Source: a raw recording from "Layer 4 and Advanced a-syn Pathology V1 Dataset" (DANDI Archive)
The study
Alpha-synuclein preformed fibrils, which seed Lewy-like aggregates, were injected into mouse primary visual cortex (V1), and neuronal calcium was imaged there in vivo months later: layer 4 at 3-6 months and, in other mice, an advanced stage of pathology.

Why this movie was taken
It is one of many runs collected to follow V1 activity after injection, not chosen for what it shows. Live Scnn1a-Cre:GCaMP8s mouse 1155, 6 months after injection; the file does not say whether it got fibrils or was a control. The run is labelled DG, read as drifting gratings; stimulus times are not stored. Two-photon imaging of GCaMP8s, mainly in layer 4 excitatory neurons, brighter when they fire; it does not label aggregates. Left: fluorescence, fixed contrast. Right: same field, rise above each pixel's 30th percentile in this clip (dF/F), black 0% to white +52%; fine speckle is noise, embossed edges are tissue motion. The clip is an excerpt (raw frames 639-1238 of 1500, 10 Hz), 4 averaged per frame: 150 frames, 0.4 s apart, 0-59.6 s. Frames rigidly aligned and smoothed; bleaching not corrected. Scale not recorded; the picture may be rotated or mirrored.

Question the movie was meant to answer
During a visual stimulation run, which labelled cells or regions in this field change in fluorescence, if any, when, and how are the changes distributed?

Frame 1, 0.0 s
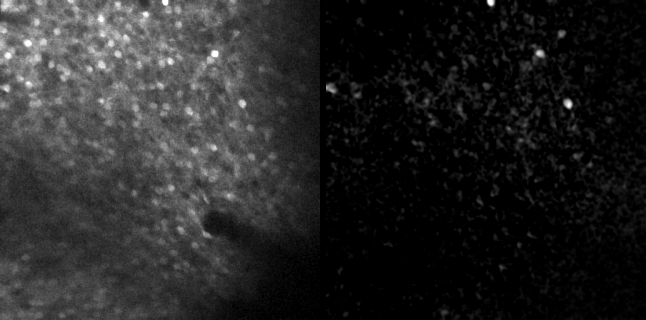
Layer 4 excitatory neurons of the primary visual cortex are the main input stage here: in normal mouse V1 they receive thalamic axons, amplify that drive through recurrent connections, and are held in check by inhibitory interneurons that this label leaves dark. When a neuron fires, calcium enters through voltage-gated channels and binds GCaMP8s, so its soma brightens quickly and fades over a fraction of a second to seconds as calcium is pumped out. Drifting gratings would be expected to recruit different, scattered subsets of cells as the orientation changes, and the run tests how this population responds six months after injection. Whether this mouse carries seeded alpha-synuclein is unknown.

The network is already running, since the excerpt opens about a minute into the recording, and its activity is sparse. Dozens of somata are visible, densest in one corner of the field, but only about four or five stand clearly above their own baseline, well separated from each other. Most other bright somata are dark in dF/F, so their brightness probably reflects indicator level or steady calcium rather than a current transient. The labelled cells surround a dark oval, probably a blood vessel, and thin out toward the dim margins, where silence cannot be distinguished from poor signal.

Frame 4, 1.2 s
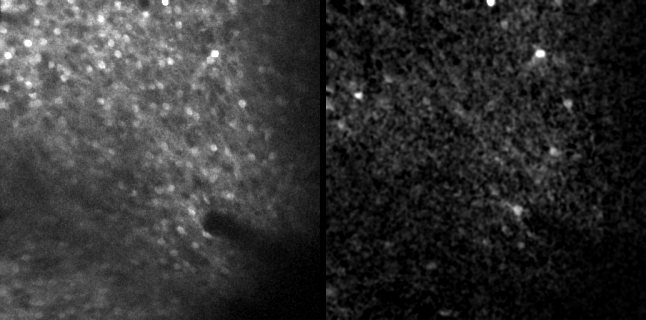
The active set is turning over cell by cell while a weak rise spreads through the tissue between the somata. One neuron in the upper part of the field stays bright throughout. Its signal above the surrounding tissue holds level to 0.8 s and slips slightly by 1.2 s, so calcium entry and clearance are roughly balanced, which suggests continued spiking rather than one brief burst. A faint streak beside its soma at 1.2 s may be calcium in its proximal dendrite or a touching cell. A neighbour that was bright at 0 s loses more than half of its signal by 0.8 s, as expected once firing slows and calcium is extruded, then partly recovers at 1.2 s, probably with new spikes. Others join separately: one beside the presumed vessel and one between it and the fading cell from about 0.8 s, and another in the dense region that is clear by 1.2 s.

The diffuse rise builds from 0.4 s and probably reflects neuropil, the mesh of labelled dendrites and axons, becoming more active together. A small focus shift could contribute, since dim regions rise too. Without stimulus times, neither change can be assigned to a grating.

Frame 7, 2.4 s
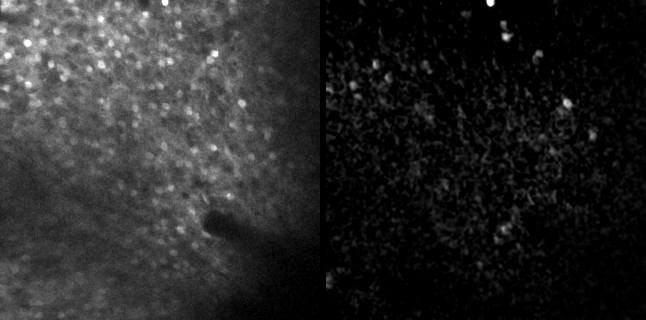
The active set keeps turning over while the diffuse rise in the neuropil collapses. The steadily bright neuron in the upper field is dimmer at 1.6 s and clearly weaker by 2.0 s, as expected if its firing slowed and calcium was extruded. A second soma-sized body touching it then stands out, so the streak seen beside it at 1.2 s may belong to this neighbour.

Other cells take over separately: one above this pair brightens from 1.6 s and is strong by 2.0 s, one near the dim margin rises at 1.6 s, and a few somata on the vessel side rise briefly at 2.0 s. The cell that had partly recovered at 1.2 s is almost lost at 2.0 s, then rebounds at 2.4 s, probably from new spiking. The top-edge cell stays bright throughout.

The neuropil is still raised at 1.6 s and falls most steeply after 2.0 s, perhaps as shared input wanes, although so abrupt a field-wide drop could partly be a focus shift.

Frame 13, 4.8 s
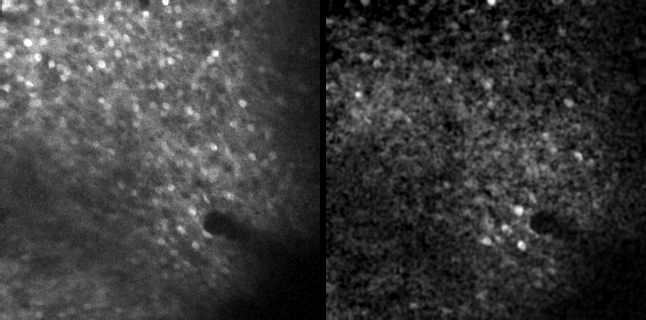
Activity passes from scattered single neurons to a local group beside the presumed vessel, and the neuropil then rises across the field. A mid-field neuron brightens abruptly at 2.8 s and has nearly faded by 3.6 s, consistent with a brief burst followed by calcium clearance. The cell that rebounded at 2.4 s stays strong through 3.6 s before declining, which suggests longer or repeated firing. The cell above the upper pair follows a similar course.

From 4.0 s, several neurons near the vessel rise together, and about four stand out by 4.8 s. Shared thalamic or recurrent drive could recruit such neighbours. Slight motion may exaggerate the signal along the vessel edge, but distinct somata also brighten in raw fluorescence.

The neuropil rises weakly at 2.8 s, falls away by 3.6 s, then jumps at 4.8 s, so the earlier collapse was one dip in a fluctuating signal. Raw fluorescence over the dark vessel also rises, by about 9%, the same proportion as the whole field. Since the lumen holds no neurons, part of the diffuse signal must be light from outside the focal plane or a change in overall brightness, and it cannot all be read as local neuropil firing.

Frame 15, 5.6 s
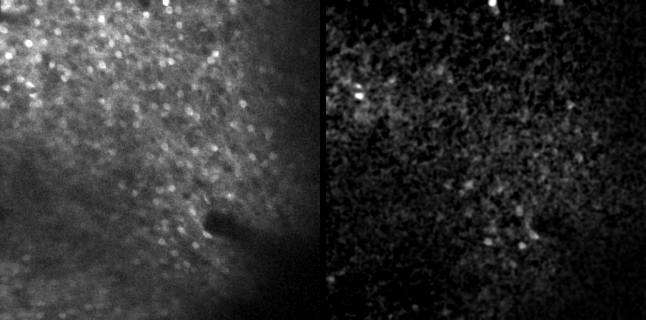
The group beside the presumed vessel winds down cell by cell, and the strongest somatic activity moves to the dense region. The soma nearest the vessel fades through 5.2 s and is weak by 5.6 s, and another member is almost lost, consistent with firing slowing and calcium being cleared. A third is strongest at 5.2 s before dimming. Even if shared input recruited these neurons, they did not stop together. Two cells just beyond the group rise weakly at 5.2 s, and one persists.

In the dense region, a neuron already active at 4.8 s climbs sharply by 5.2 s, and a close neighbour joins at 5.6 s. The diffuse signal falls by about half from 4.8 to 5.6 s but stays above its level before the jump, so the neuropil is waning rather than silent; around the dense-region pair it stays slightly raised.

The streak along the vessel edge at 5.6 s may be a labelled structure or slight displacement of the wall. Sideways motion of this size cannot explain the field-wide fall, whereas reduced shared input or a focus change could.

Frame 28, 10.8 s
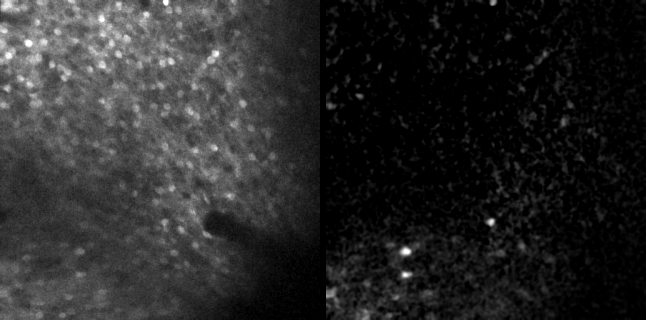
The active set shifts away from the dense region, and by 10.8 s the strongest transients are in the opposite, sparser corner. Of the close pair in the dense region, one cell dims by 6.0-6.4 s, is strong again from 6.8 to 8.0 s, and then declines, probably because a second burst followed the first. Its neighbour is mostly lost by 7.2 s, so adjacent cells keep separate time courses. An upper-field neuron flares at 6.4 s and fades over about 1.5 s, while two near the dim margin stay raised from about 7.2 to 9.2 s.

The neuropil rises at 6.4 s, falls in the dense region by 7.2 s, recovers at 9.2 s and nearly vanishes there by 10.8 s. As it wanes, a few vessel-side somata stand out at 9.6 s. At 10.4 s one soma in the sparse corner and one beside the presumed vessel brighten abruptly, and a second sparse-corner soma follows by 10.8 s, consistent with new firing in all three. The corner's diffuse signal rises too, perhaps through local drive, but the opposite changes across the field could also reflect tissue tilting through the focal plane, so how far activity really moved is uncertain.

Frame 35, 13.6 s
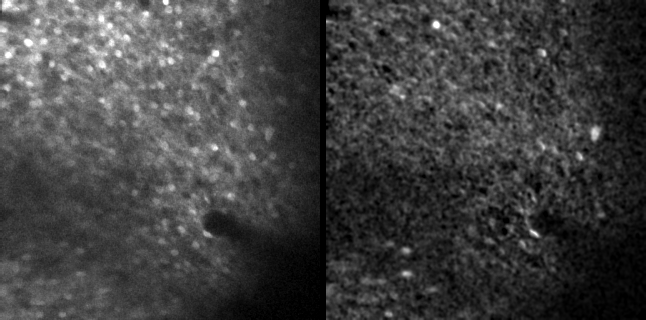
The field passes through a quiet spell in which a few neurons keep firing, then the neuropil rises again with a different set of active cells. One sparse-corner neuron declines gradually from its 10.8 s peak, keeping about half of its signal at 12.8 s, while the other brightens again at 12.4 s before falling by 13.6 s. Such different courses in neighbours, while the haze around them has dimmed, make real firing more likely than tilt. The cell near the vessel is mostly lost by 12.0 s, consistent with a shorter burst.

Meanwhile a neuron near the top edge, first clear at 11.2-11.6 s, brightens to a peak at 13.6 s, and an upper-field neuron becomes prominent by 12.0 s and wanes at 13.6 s. Another neuron between these two flares only around 13.2 s, and a cell near the dim margin brightens abruptly at 13.6 s, also in raw fluorescence.

Neuropil recovers weakly from 12.0 s and jumps at 13.6 s. Whole regions then brighten by similar amounts, roughly 12-14% above baseline, which sideways motion cannot produce even though it embosses the soma edges; shared drive, a focus shift or out-of-focus light remain possible.

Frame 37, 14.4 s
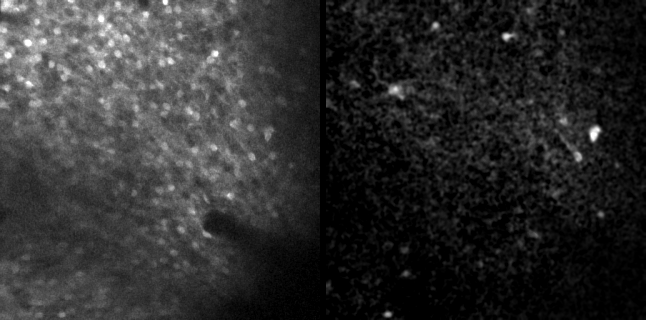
Several neurons keep firing, or start to, while the neuropil falls back, so somatic activity separates from the diffuse signal. The cell near the dim margin jumps to its peak at 14.0 s and holds most of it at 14.4 s, suggesting continued spiking that nearly balances clearance. A neuron at the edge of the dense region, weak at 13.6 s, climbs steadily, and another in the upper field rises to stand out at 14.4 s. These gains run against the field-wide drop, which favours real firing.

Beside the dim-margin cell, a smaller soma dips at 14.0 s and brightens at 14.4 s with a thin, straight process running from it, probably a dendrite carrying calcium, although a slight focus change could also bring it into view.

The neuron near the top edge fades from its 13.6 s peak, as do two in the sparse corner, while a third there stays bright. The neuropil is already falling by 14.0 s, while the embossing at soma edges is still present, and keeps falling to 14.4 s. The fall therefore does not simply follow the loss of lateral motion, and waning shared input or a focus change fits better.

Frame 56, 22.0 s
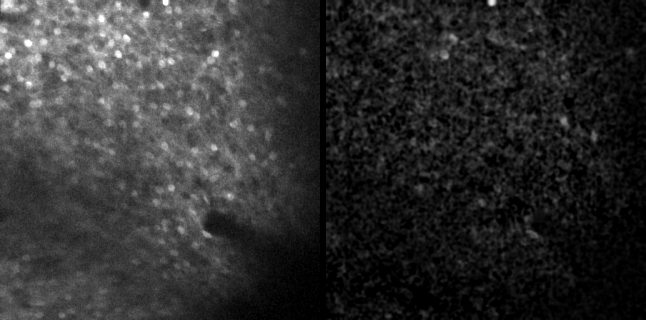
Layer 4 activity passes from a few strong cells to a weak, widespread recruitment, then a lull. The dim-margin neuron loses most of its signal by 15.6 s, as expected when firing stops and calcium is extruded, while its smaller companion persists and brightens again at 16.4 s. The companion's process is no longer visible by 15.6 s, consistent with dendritic calcium clearing faster than somatic calcium, or with a focus change.

From 16.0 s, and strongest around 16.4 s, many somata from the upper field to the vessel are modestly raised together with the neuropil, suggesting shared drive, though a focus change may add to it. Most fade by 18.4 s, and at 18.8-19.2 s the field is nearly silent except for the top-edge neuron, which fires again from 18.4 s and remains bright at 22.0 s.

At 20.8 s an upper-field neuron flares with branching processes beside it, probably its dendrites filling with calcium; faint processes are already visible there 0.4 s earlier. The soma also brightens in raw fluorescence, halves within 0.4 s and is near baseline by 21.6-22.0 s, implying a short burst and showing how quickly calcium clearance can dim this indicator. The neuropil rises with it and partly subsides.

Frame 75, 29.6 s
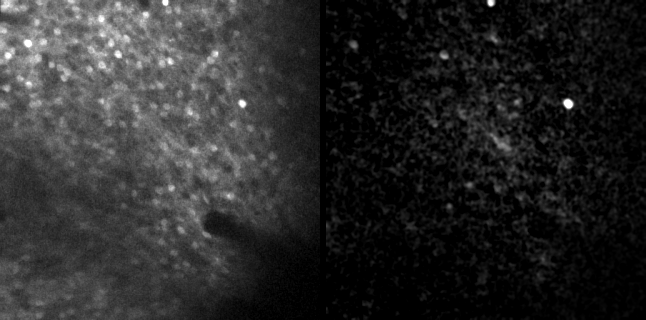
Layer 4 moves from a brief, scattered recruitment through near-silence to one neuron firing strongly. A neuron in the sparser part of the field brightens from 22.4 s, peaks at 22.8 s and declines over the next two seconds, and another at the field's edge joins at 23.2 s as nearby neuropil rises. By 24.4 s separate bodies in mid-field, in the sparse corner and against the presumed vessel stand out. Shared input could recruit so dispersed a set. Most fade by 25.6 s, and the neuropil reaches its lowest level at 27.2 s, when only a few upper-field neurons are raised, one of them for barely a second.

At 28.0 s the neuron toward the dim margin that was bright at 0 s and again around 3 s fires: it is at baseline at 27.6 s and reaches its full height by 28.4 s, beyond the dF/F scale and conspicuous in raw fluorescence. It remains bright at 29.6 s, probably through a strong or repeated burst, with little neuropil rise around it, so field-wide drive or focus alone cannot explain it. The top-edge neuron, which had faded, also returns. A faint mid-field streak at 29.6 s may be a dendrite carrying calcium.

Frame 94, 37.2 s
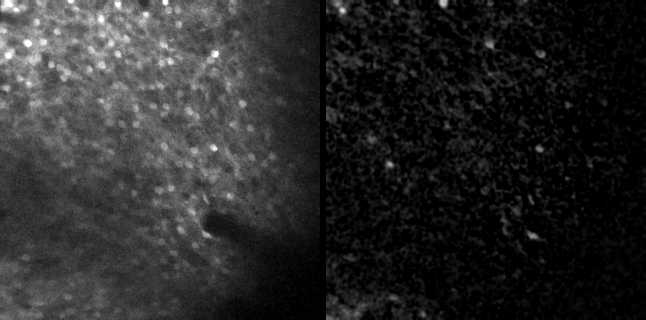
Layer 4 passes from one neuron's prolonged discharge to a dispersed set of active cells. In raw fluorescence the neuron toward the dim margin drops by nearly a third to 30.4 s, returns to its full height at 31.6 s, falls in steps to about half by 33.6 s, rises again at 35.2 s and is almost at baseline by 37.2 s. Fresh rises need new calcium entry, so repeated bursts at a falling rate explain this better than one slowly cleared transient; the brief burst at 20.8 s had halved in 0.4 s. In other fibril-seeded mice, with pathology induced from the striatum, cortical calcium transients decayed normally (PMC8643497), and nothing here ties this cell to pathology.

The neuropil collapses by 30.4 s while that cell stays bright, then rebuilds from 32.8 s, most in the dense region. At 34.8 s three widely separated neurons stand out, in the dense corner, mid-field and sparser tissue. All climb to about 35.6 s as the neuropil falls and are weaker by 37.2 s, which favours real firing, perhaps started by shared input.

A neuron nearer the vessel flares only around 36.0 s. A second top-edge cell, rising from 35.2 s, is strong by 36.8 s, while the first has faded by 37.2 s and two upper-field cells are weakly raised. The new crescent against the vessel may be motion or a labelled structure.

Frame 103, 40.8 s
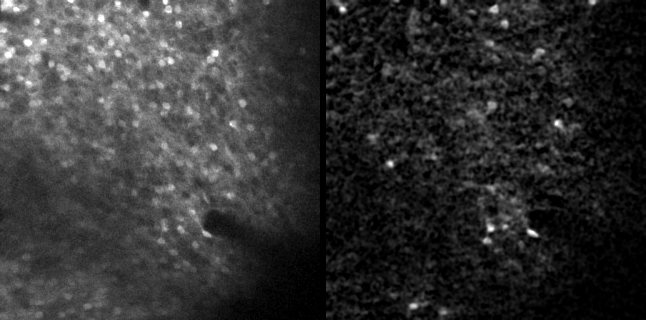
Layer 4 falls into a lull about as deep as the one near 31 s, then recruits a local group beside the presumed vessel again. Through the lull, one neuron in the sparser tissue keeps its signal: it weakens to 38.0 s, recovers by 38.4 s and stays bright to 40.8 s. Renewed or continued spiking explains this better than slow clearance of a single burst.

The neuropil rises at 38.4 s, when a neighbour of that cell flares briefly, then nearly vanishes from 38.8 to 39.6 s. A sparse-corner neuron brightens abruptly at 39.2 s, in the depth of this lull, and outlasts it, so it probably fired independently of the diffuse signal; a second one there joins by 40.8 s. An upper-field neuron also flares at 39.2 s and again at 40.4 s.

Neuropil returns from 40.0 s. By 40.4-40.8 s two neighbouring somata near the vessel and one toward the dim margin stand out, also in raw fluorescence, as if shared drive recruited them. The vessel-edge crescent persists faintly at 38.8 s after the haze has gone, then swells into a compact bright body with a strand beside it at 40.4 s, its strongest appearance so far. A real soma or process at the vessel wall is therefore likely, although wall displacement could add to it.

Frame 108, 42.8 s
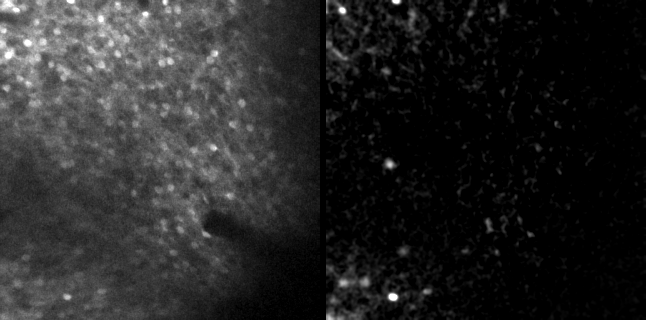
Layer 4 activity leaves the vessel-side group and re-emerges in the sparse corner, carried by different neurons from before. The group and the neuron toward the dim margin fade from 41.6 s, as firing slows and calcium is cleared. The two sparse-corner neurons weaken by 42.0 s, and the brighter is near baseline by 42.8 s. At 42.4 s a neighbour of theirs brightens abruptly, also in raw fluorescence, and is brighter still at 42.8 s as several weaker somata around it rise, perhaps through local recurrent drive.

The neuron in the sparser tissue weakens to 42.0 s, then rebounds, probably with new spiking. The dense-corner neuron stays active, and a top-edge neuron stands out by 42.8 s.

The neuropil sinks, returns briefly at 42.4 s, then nearly vanishes except in the two corners far from the dim margin. That lopsided pattern resembles 10.8 s, and tissue tilt may contribute. The vessel-edge body holds its signal through 42.0 s while the haze and its neighbours fade, which again points to a real soma or process rather than motion alone.

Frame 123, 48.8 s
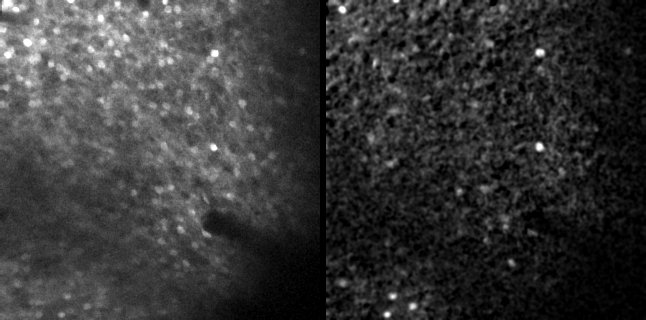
Layer 4 firing hands over cell by cell through another lull, then two widely separated neurons on the side toward the dim margin fire strongly. The neuron in the sparser tissue has lost about half of its signal by 44.8 s and nearly all by 46.0 s, as its long activity ends. Others take turns lasting from about one to three seconds: a neuron between mid-field and the upper field peaks at 43.6-44.0 s, one near the vessel at 44.8 s, and one in the dense region and one at the dim margin at 46.0 s.

In the sparse corner, the leading neuron persists through 48.0 s, while another beside it jumps and overtakes it at 46.8 s; a third rises at 47.2 s and again at 48.8 s. Local recurrent drive may link them, but they peak separately.

Of the two late neurons, one, also active at 0 s, is strong by 48.0 s, when the neuropil is almost absent. The other peaks at 45.2 s, is nearly lost by 48.0 s and rebounds abruptly at 48.4 s, also in raw fluorescence, so it probably burst again.

The neuropil's last remnant shifts from the sparse-corner side toward the dim-margin side by 48.0 s, which tilt could explain. It then jumps at 48.4-48.8 s across every region. Motion embosses the somata but cannot raise whole regions, so shared drive, a focus shift or out-of-focus light is the likelier source.

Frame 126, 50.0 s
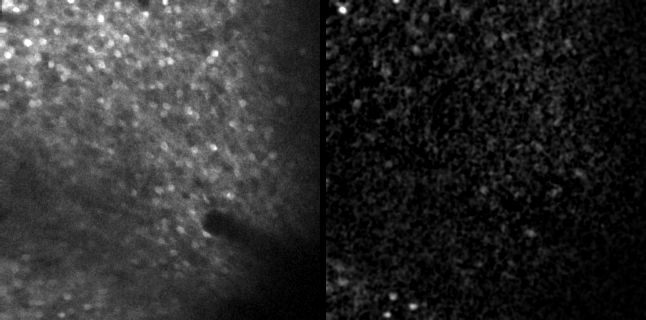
Layer 4 drops back into a lull as the two strong neurons toward the dim margin stop firing within about a second. Both are weaker at 49.2 s and close to baseline by 49.6-50.0 s, and they dim in raw fluorescence too. The sliver left at one soma's edge at 49.6 s suggests slight displacement as well. If this is mostly calcium clearance, it shows how quickly the signal can fall here, which supports continued firing as the reason for the much slower decline after 32 s.

Between the dense region and the vessel, one neuron rises to a peak at 49.2 s and has lost about half of its signal by 50.0 s, consistent with a short burst. The vessel-edge body returns at 49.2-49.6 s while the neuropil is falling, so the two again separate.

In the sparse corner, one of the trio strengthens to 49.2 s and the others weaken only slowly, and the dense-corner and top-edge neurons stay bright, so firing does not stop everywhere. The neuropil falls steadily through the interval across the whole field, as expected if a shared drive subsides, although focus may contribute.

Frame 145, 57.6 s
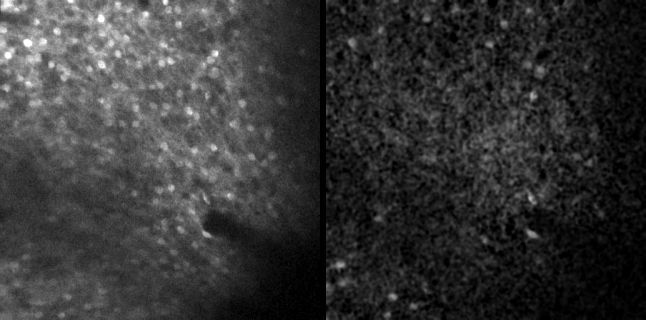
Layer 4 drops through two near-silences, around 50.8-51.6 s and 55.2-55.6 s, with brief firing in different neurons in and between them. An upper-field neuron stands out for a single moment at 51.2 s and is gone 0.4 s later. A pair in the dense region is active around 52.4-53.6 s. The neuron beside the vessel that fired at 10.4 s, and another toward mid-field, brighten at 54.4 s, peak at 54.8 s and are nearly the only signals left at 55.2 s. Two more upper-field cells flare at 56.4 s and have mostly faded by 57.6 s, when another nearby, which peaked at 57.2 s, is still active. Most of these signals last about a second or less, consistent with short bursts and fast calcium clearance. The sparse-corner trio weakens but never quite disappears, so some of its cells probably keep firing at a low rate.

The vessel-edge crescent appears at 52.0-52.4 s, becomes a compact bright body by 53.2 s as the haze around it falls, is gone at 55.2 s and returns by 56.4 s. This strengthens the case for a real soma or process, though displacement of the vessel wall could still contribute.

By 57.6 s the neuropil is broadly raised, most in mid-field, with little embossing, so shared synaptic drive is plausible, but a focus shift is not excluded.

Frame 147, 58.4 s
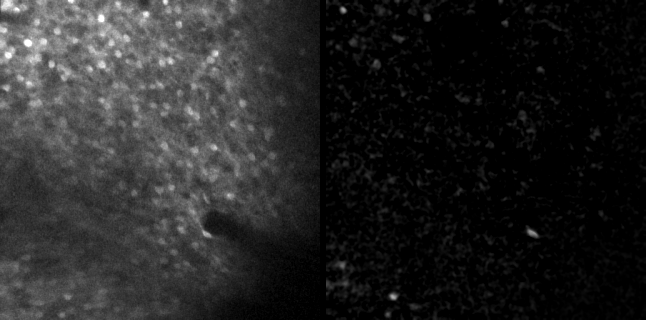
Layer 4 drops into another near-silence within 0.8 s, and a small mid-field group fires briefly on the way down. The neuropil is clearly weaker by 58.0 s and almost gone by 58.4 s. Against that fall, two or three neighbouring somata brighten at 58.0 s and are only faint 0.4 s later. Their timing suggests a short burst, perhaps helped by local recurrent drive, though focus could have sharpened it.

The upper-field neurons that were active at 57.6 s mostly fade, and so does the elongated body just above the presumed vessel. One sparse-corner neuron strengthens at 58.0 s and stays bright at 58.4 s, and a dense-corner neuron stands out by then, so firing probably continues in scattered cells.

The vessel-edge crescent dims at 58.0 s, then recovers as the field goes dark, separating again from the neuropil. The faint remnant lies toward the sparse-corner side, so tilt may again deepen this lull.

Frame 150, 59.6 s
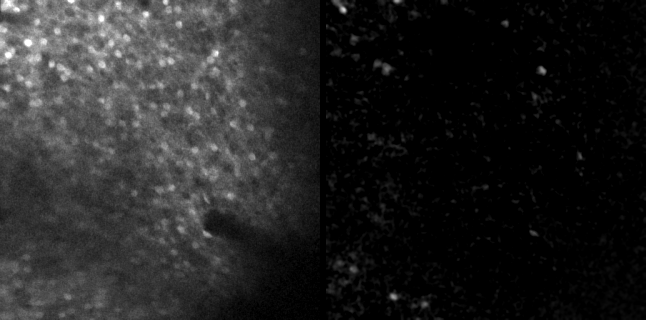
Layer 4 ends the excerpt still in its lull, with separate neurons firing while the neuropil stays almost silent. An upper-field neuron, barely raised at 58.4 s, brightens abruptly at 58.8 s, peaks at 59.2 s and is much weaker by 59.6 s; its raw fluorescence rises too, so a burst followed by calcium clearance is the likely cause. A faint strand and small spot below it at 59.2 s may be its dendrite, though the spot outlasts the peak and could be another cell.

In the dense region, one neuron brightens at 58.8 s, its touching neighbour joins at 59.2 s, and the neighbour is the stronger by 59.6 s. This looks like another handover, perhaps through shared or recurrent input. The sparse-corner neuron persists as weaker neighbours rise, and the dense-corner neuron stays active.

The vessel-edge crescent fades steadily in an already quiet field, consistent with calcium clearance, although wall displacement remains possible. Across the excerpt, firing is sparse and dispersed, but without stimulus times or injection identity it cannot be tied to gratings or pathology.

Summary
In V1, layer 4 excitatory neurons combine thalamic and recurrent input. When one fires, calcium enters and GCaMP8s brightens, then dims as calcium is cleared. Here firing stayed sparse, and the active set kept changing. A few separated neurons were active at 0 s, a group beside the presumed vessel at 4.8 s, a dense-region pair at 5.6 s and the sparse corner from 10.4 s. Widespread weak recruitment around 16.4 s gave way to near-silence at 18.8-19.2 s. One neuron toward the dim margin, already active at 0 s, dominated from 28.0 s, peaked again at 31.6 s, rose once more at 35.2 s and was near baseline by 37.2 s. The vessel-side group returned at 40.4-40.8 s, the sparse corner led from 42.4 s, and two neurons toward the dim margin fired strongly around 48.8 s. Lulls near 51, 55.2 and 58.4 s were broken by short bursts, and scattered cells were still active at 59.6 s. The diffuse neuropil signal rose and fell repeatedly, often separately from somata. It changed over the dark vessel too, so out-of-focus light or overall brightness contributes; sideways motion does not explain the regional rises, but focus may.

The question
The movie answers this partly. Many labelled somata change, but only a few stand out at once, and they are dispersed across the field with occasional local groups. Their rises are usually abrupt and last about a second to several seconds, and some neurons return, such as an upper-field cell active at both 0 and 48.8 s and a vessel-side cell active at 10.4 and 54.8 s. The frames at 5.6 s (dense region and vessel side), 29.6 s (one dominant neuron) and 48.8 s (dim-margin side and sparse corner) show this best; 59.6 s shows scattered firing with little neuropil. Diffuse changes are less secure because of focus, out-of-focus light and possible tilt, although they tend to recur about every 4 s, which could reflect the stimulus cycle. Without stimulus times, grating responses and tuning cannot be identified, and without injection identity, nothing can be assigned to pathology.

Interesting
1. One neuron toward the dim margin stayed bright from 28.0 s for more than 7 s, with renewed rises at 31.6 and 35.2 s, whereas a short burst at 20.8 s halved in 0.4 s and two other neurons lost their signal within about a second after 48.8 s. Repeated firing is likelier than slow clearance (moderate to high confidence). Other fibril-seeded mice, seeded from the striatum, showed normal transient decay in cortex (PMC8643497). Stimulus times and repeated trials would test visual drive; cell-attached recording with imaging would separate spiking from clearance.

2. Somata and neuropil often separated: neurons brightened at 14.4 and 58.8 s while neuropil fell or stayed low. The diffuse signal had a roughly 4 s rhythm, also the strongest rate in two of four other grating runs but not in the other grating run or the spontaneous run from this mouse. In layer 2/3, neuropil follows gratings more reliably than somata and shares stimulus-independent fluctuations over at least 200 micrometres (PMC5519560). Neuropil may thus follow stimulus cycles or arousal while individual neurons follow selective drive. I am confident of the separation, but the rhythm is tentative: it is not significant when all rates are searched. Stimulus timestamps would test it directly, an activity-independent fluorophore would correct for focus, and pupil and locomotion records would test arousal.

3. Neighbours were active close together but peaked separately, as in the sparse corner at 46.8-49.2 s and a touching pair at 58.8-59.6 s. This could reflect local recurrence or staggered shared input (low confidence). Neuropil-corrected correlations against distance would test clustering, and single-cell optogenetic stimulation would test coupling.

